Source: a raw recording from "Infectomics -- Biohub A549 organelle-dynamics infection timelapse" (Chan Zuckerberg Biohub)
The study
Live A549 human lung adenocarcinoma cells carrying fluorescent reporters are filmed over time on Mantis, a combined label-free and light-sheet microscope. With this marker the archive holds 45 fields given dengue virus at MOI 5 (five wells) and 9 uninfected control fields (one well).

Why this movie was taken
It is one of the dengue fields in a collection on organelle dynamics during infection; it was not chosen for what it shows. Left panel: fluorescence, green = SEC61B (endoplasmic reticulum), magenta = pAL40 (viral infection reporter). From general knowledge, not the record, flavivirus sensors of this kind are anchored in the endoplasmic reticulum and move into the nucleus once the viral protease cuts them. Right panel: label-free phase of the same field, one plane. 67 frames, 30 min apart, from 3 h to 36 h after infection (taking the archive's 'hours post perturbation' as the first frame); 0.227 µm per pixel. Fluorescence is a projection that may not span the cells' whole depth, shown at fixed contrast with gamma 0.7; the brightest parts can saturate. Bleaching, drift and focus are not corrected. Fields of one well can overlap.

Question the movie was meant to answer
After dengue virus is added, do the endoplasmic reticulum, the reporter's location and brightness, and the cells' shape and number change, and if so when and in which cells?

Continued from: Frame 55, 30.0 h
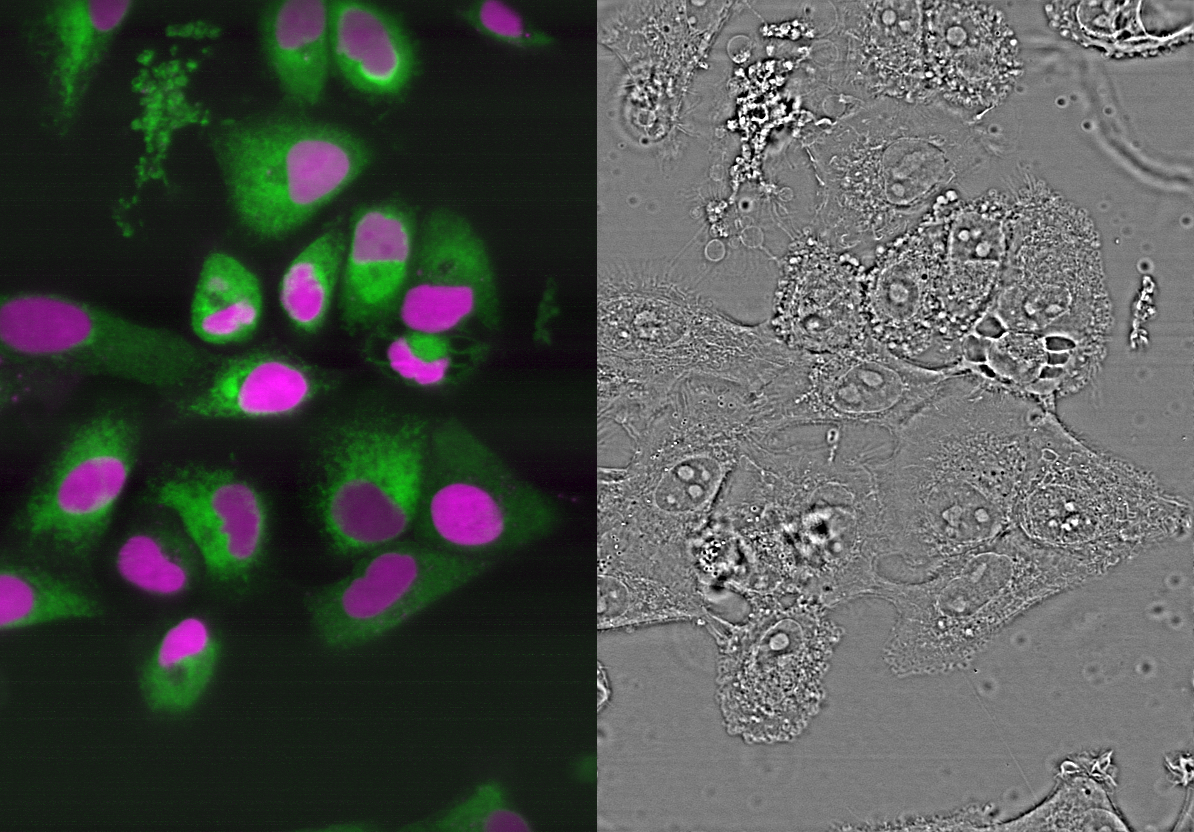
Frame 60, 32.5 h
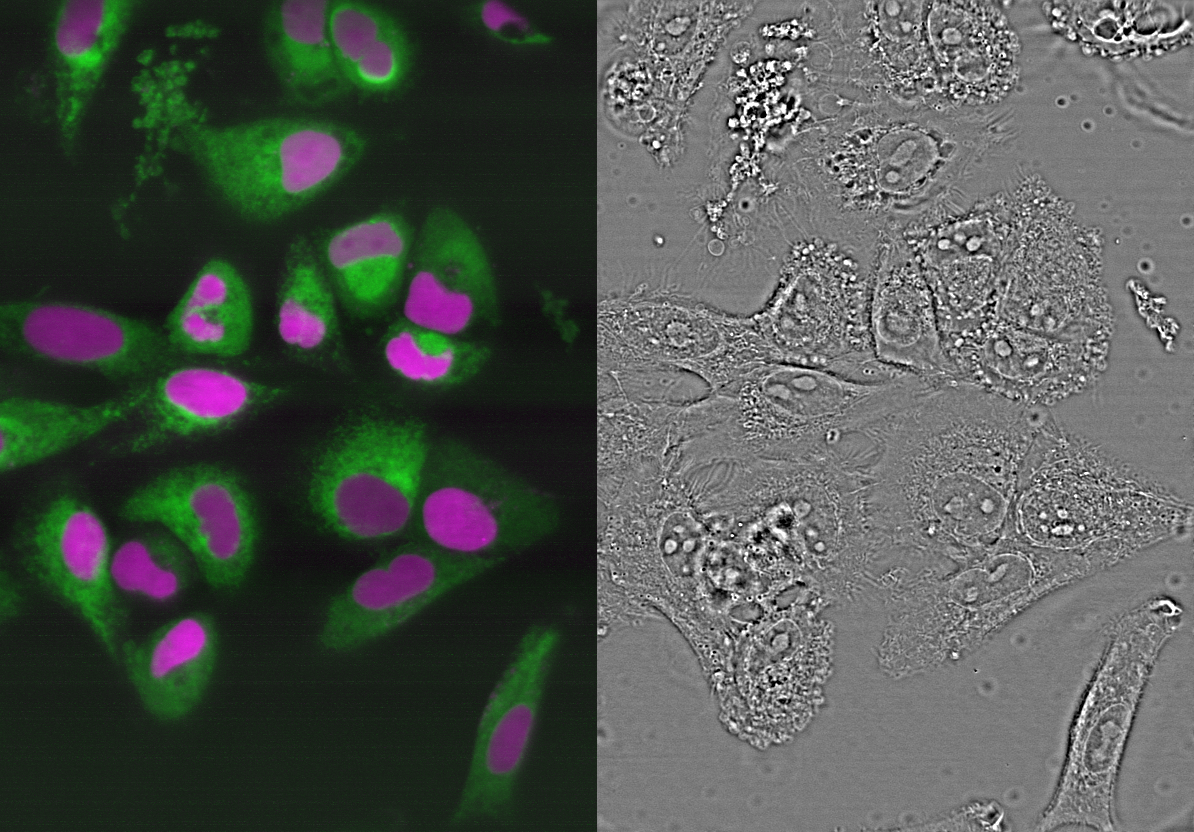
The severely vacuolated cell at the cluster's right side recovers, so its swelling was not a committed death programme. Its clear compartments have shrunk to a few at the margin by 30.5 h and are gone by 31.0 h, when it has respread as continuous cytoplasm. Its strongly reporter-positive nucleus still curves around a dense SEC61B patch. The compartments were lost over about two hours from their peak, which fits gradual draining or resorption and weakens the case for irreversible paraptosis, though it does not identify the membranes.

At the cluster's upper left, a small cell's nucleus becomes deeply lobed around an ER-containing centre by 30.5 h and remains so. Because it stays spread and keeps its reporter, this resembles nuclear indentation more than apoptotic fragmentation. Its right-hand neighbour contracts and dims at 32.0 h, then flattens with nuclear reporter partly restored at 32.5 h. Movement out of the imaged depth is likelier than lost and re-imported reporter.

The narrow cell, which had stayed against the lower edge, extends back into the field with a single moderately reporter-positive nucleus. I see no division or new death.

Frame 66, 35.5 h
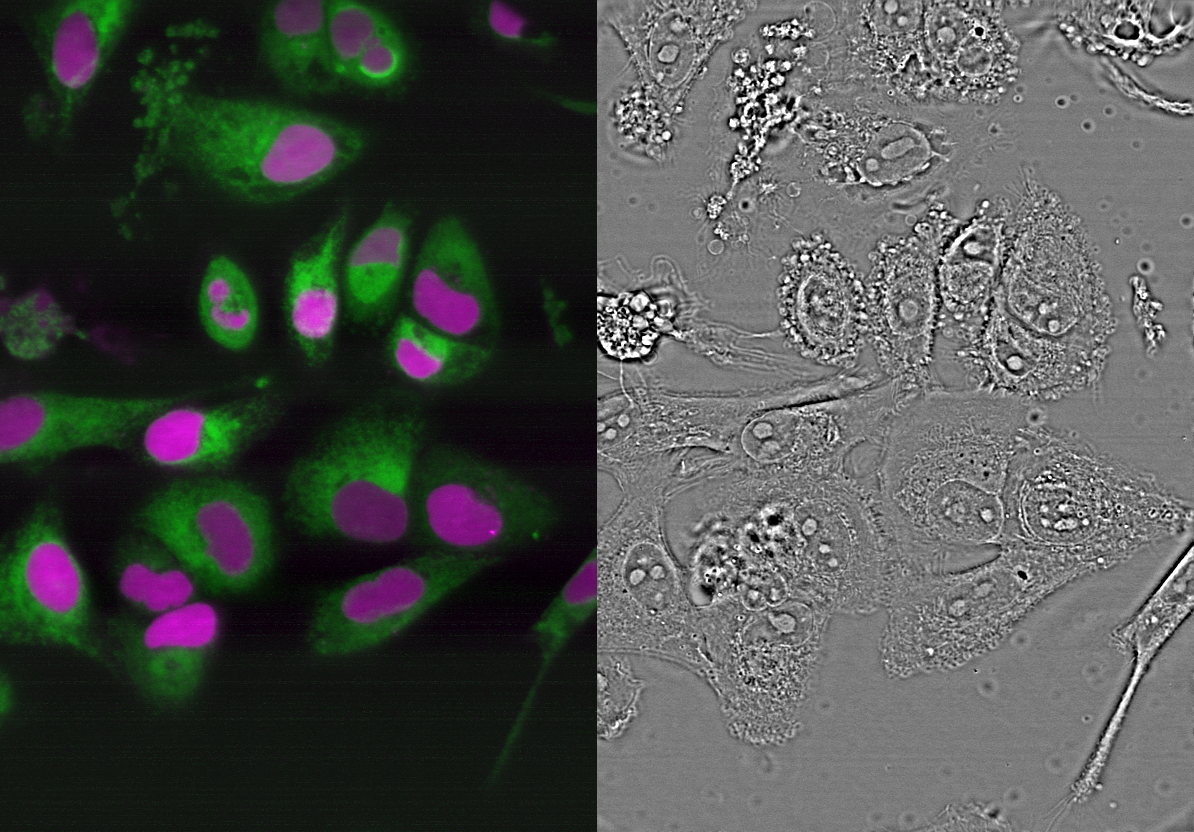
Another reporter-positive cell dies abruptly, the flat one at the cluster's left edge. At 32.5 h it is spread with a large, smooth nucleus. By 33.0 h it is a blebbing, SEC61B-filled body with clumped pAL40, tethered by long retraction fibres to where it had been attached. Its reporter then fades faster than its beaded ER, again apoptosis-like, with soluble fragment probably lost through failing membranes. Its nuclear signal was moderate, and brighter neighbours survive, so reporter level still does not predict which cell dies.

The small cell with the lobed nucleus, which touched the dying cell, loses that contact and compacts into an oval. Its nucleus stays lobed without scattering, so it is stressed rather than clearly dying. One topmost cell's nucleus pinches into two rounded profiles by 35.5 h without rounding of the cell, favouring deep lobing over mitosis.

The bright spindle-shaped cell rounds its nucleus and moves its ER to one side, probably while migrating, and the narrow cell crawls off trailing a long tail. I see no mitosis.

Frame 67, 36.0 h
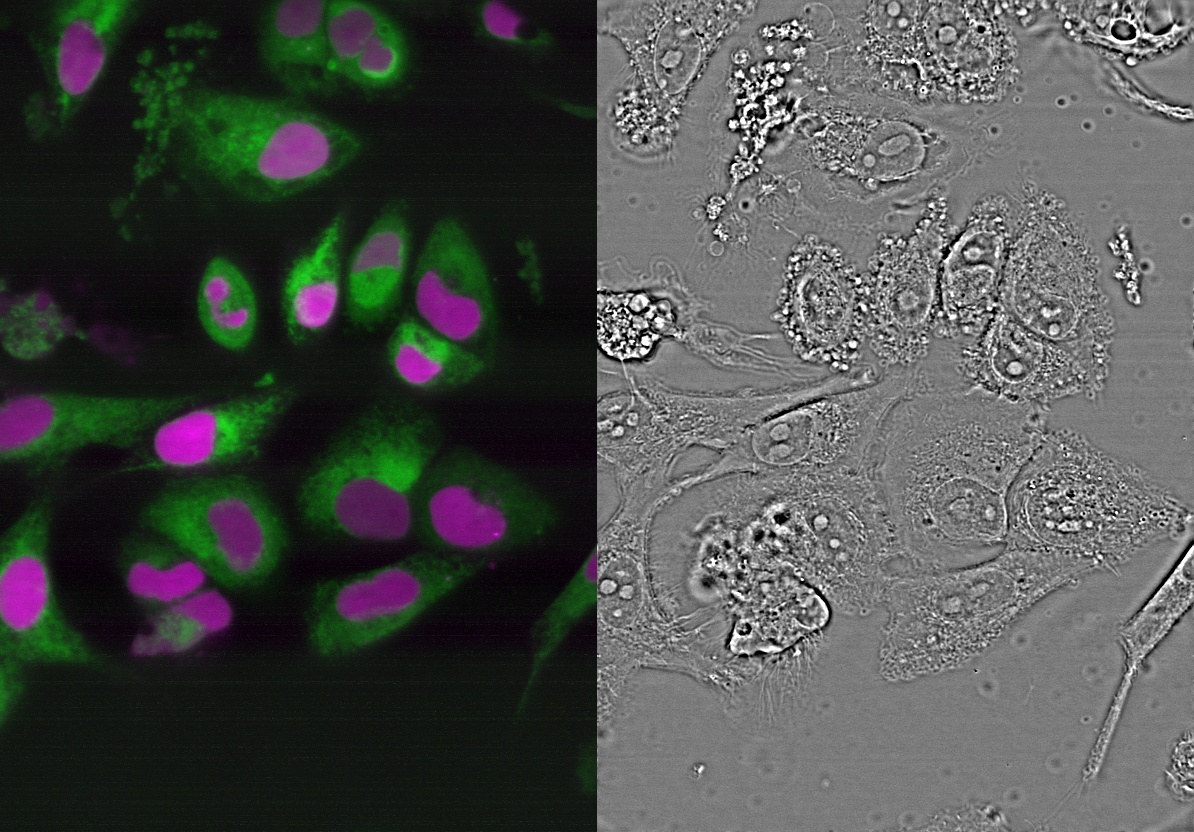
The movie ends with another collapse, this time in one of the most strongly reporter-positive cells, next to the older corpses at the lower left. At 35.5 h it is still spread, with a smooth, bright nucleus and a wide ER. By 36.0 h its body has pulled in over short retraction fibres and SEC61B is squeezed into a small granular patch. Nuclear pAL40 has dimmed, and reporter now also fills an SEC61B-poor protrusion. Soluble fragment is probably leaking through a failing nuclear envelope into a bleb. The irregular outline and still compact nuclear signal favour early apoptosis over mitosis, but fragmentation is not yet visible.

Its neighbour stays spread with a curved nucleus, and the small cell and topmost cell keep their lobed nuclei, so nuclear distortion can persist without immediate death. Deaths now span moderate and bright cells. Uninfected fields end with reporter still cytoplasmic, nuclei dark and cells near confluence, so the nuclear switch can be attributed to infection with some confidence. Deaths like these recur in other dengue fields and look rare without virus, which makes infection a likely cause, though no death marker or viral stain shows it cell by cell.

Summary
These A549 cells gradually moved pAL40 from cytoplasmic puncta and ER-like signal at 3 h into their nuclei. Nuclear signal rose modestly by 7.5 h, appeared in several undivided cells by 9 h, and was strong in many by 12 h as their cytoplasm lost reporter. It peaked at about 18–21 h and then fell to roughly half by 36 h, only partly through bleaching. During mitosis it dispersed, then returned to daughter nuclei within about 30–60 min, as expected of a soluble, importable fragment released from the ER, probably by viral protease. Nuclear reporter did not stop division: eleven cells divided between 3.5 and 25 h, the last after about 3 h rounded. The ER mostly stayed reticular, but from about 12–15 h some cells formed dense juxtanuclear patches, rings or vacuoles, several of them transient. Deaths began at 17 h, with two sister cells at 21.5 h, then one each at 26 and 33 h and a probable one at 36 h. Shrinkage, blebbing and, in the sisters, nuclear breakup suggest apoptosis. Reporter usually faded before SEC61B in the later corpses, fitting leakage through failing membranes.

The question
Largely answered. Reporter relocation is clear by comparing 3 and 12 h: nearly all cells become positive, the triangular and rectangular lineages early and strongly, the flat lineage after its division at 14 h, and one SEC61B-rich sister last. Three uninfected fields keep reporter cytoplasmic and nuclei dark to 36 h, so baseline leakage does not explain the switch; its timing matches a similar dengue sensor, which starts at about 8 h and is half-maximal near 14 h [PMC9640912]. Dense ER patches are most numerous around 18–21 h here and in two other dengue fields and are almost absent in uninfected ones, arguing for virus over SEC61B overexpression, though not every positive cell has them. Shape changes include division, migration, nuclear lobing and collapse (17.0, 21.5, 26.0, 33.0 h). Cell number rises from about fourteen to roughly twenty by 20 h, then changes little as deaths and edge crossings offset earlier divisions, whereas uninfected fields grow toward confluence. Collapse deaths recur in other dengue fields and look rare without virus. Reporter brightness did not predict which positive cell died. Infection was not stained in individual cells, and the controls come from one well.

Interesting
1. One SEC61B-rich daughter stayed nearly reporter-free to about 21 h beside a positive sister, then rose slowly, doubling by 27 h and becoming clearly positive by 30–33 h. Late infection, perhaps by spread from neighbours, or slow cleavage could explain this. The delay is well supported, its cause not. Test by lineage tracking with viral RNA or NS3 staining and an entry block added after inoculation.

2. The polygonal cell formed SEC61B rings, divided at 16.5–17 h, and both daughters died at 21.5 h. Inherited infection load or ER damage could set a shared clock. The kinship is clear from continuous frames, the cause unknown from one pair. Test by comparing death times of sister and unrelated cells, with a caspase reporter, across infected and mock wells.

3. Large vacuoles filled one positive cell from 27.5 h, peaked near 29 h and were gone by 31 h, leaving ER packed against a curved nucleus. Vacuolated cells also occur in two other dengue fields. The recovery is clear, the membrane identity unknown. Test with LAMP1 and luminal ER markers, and electron microscopy.

4. I saw no mitosis here after 25 h, while uninfected fields kept dividing to 36 h. Accumulating infection could slow the cycle, but another dengue field still had a division near 29 h, so any block is incomplete. Confidence is low in so small a field. Test with FUCCI in infected, mock and protease-inhibited wells.

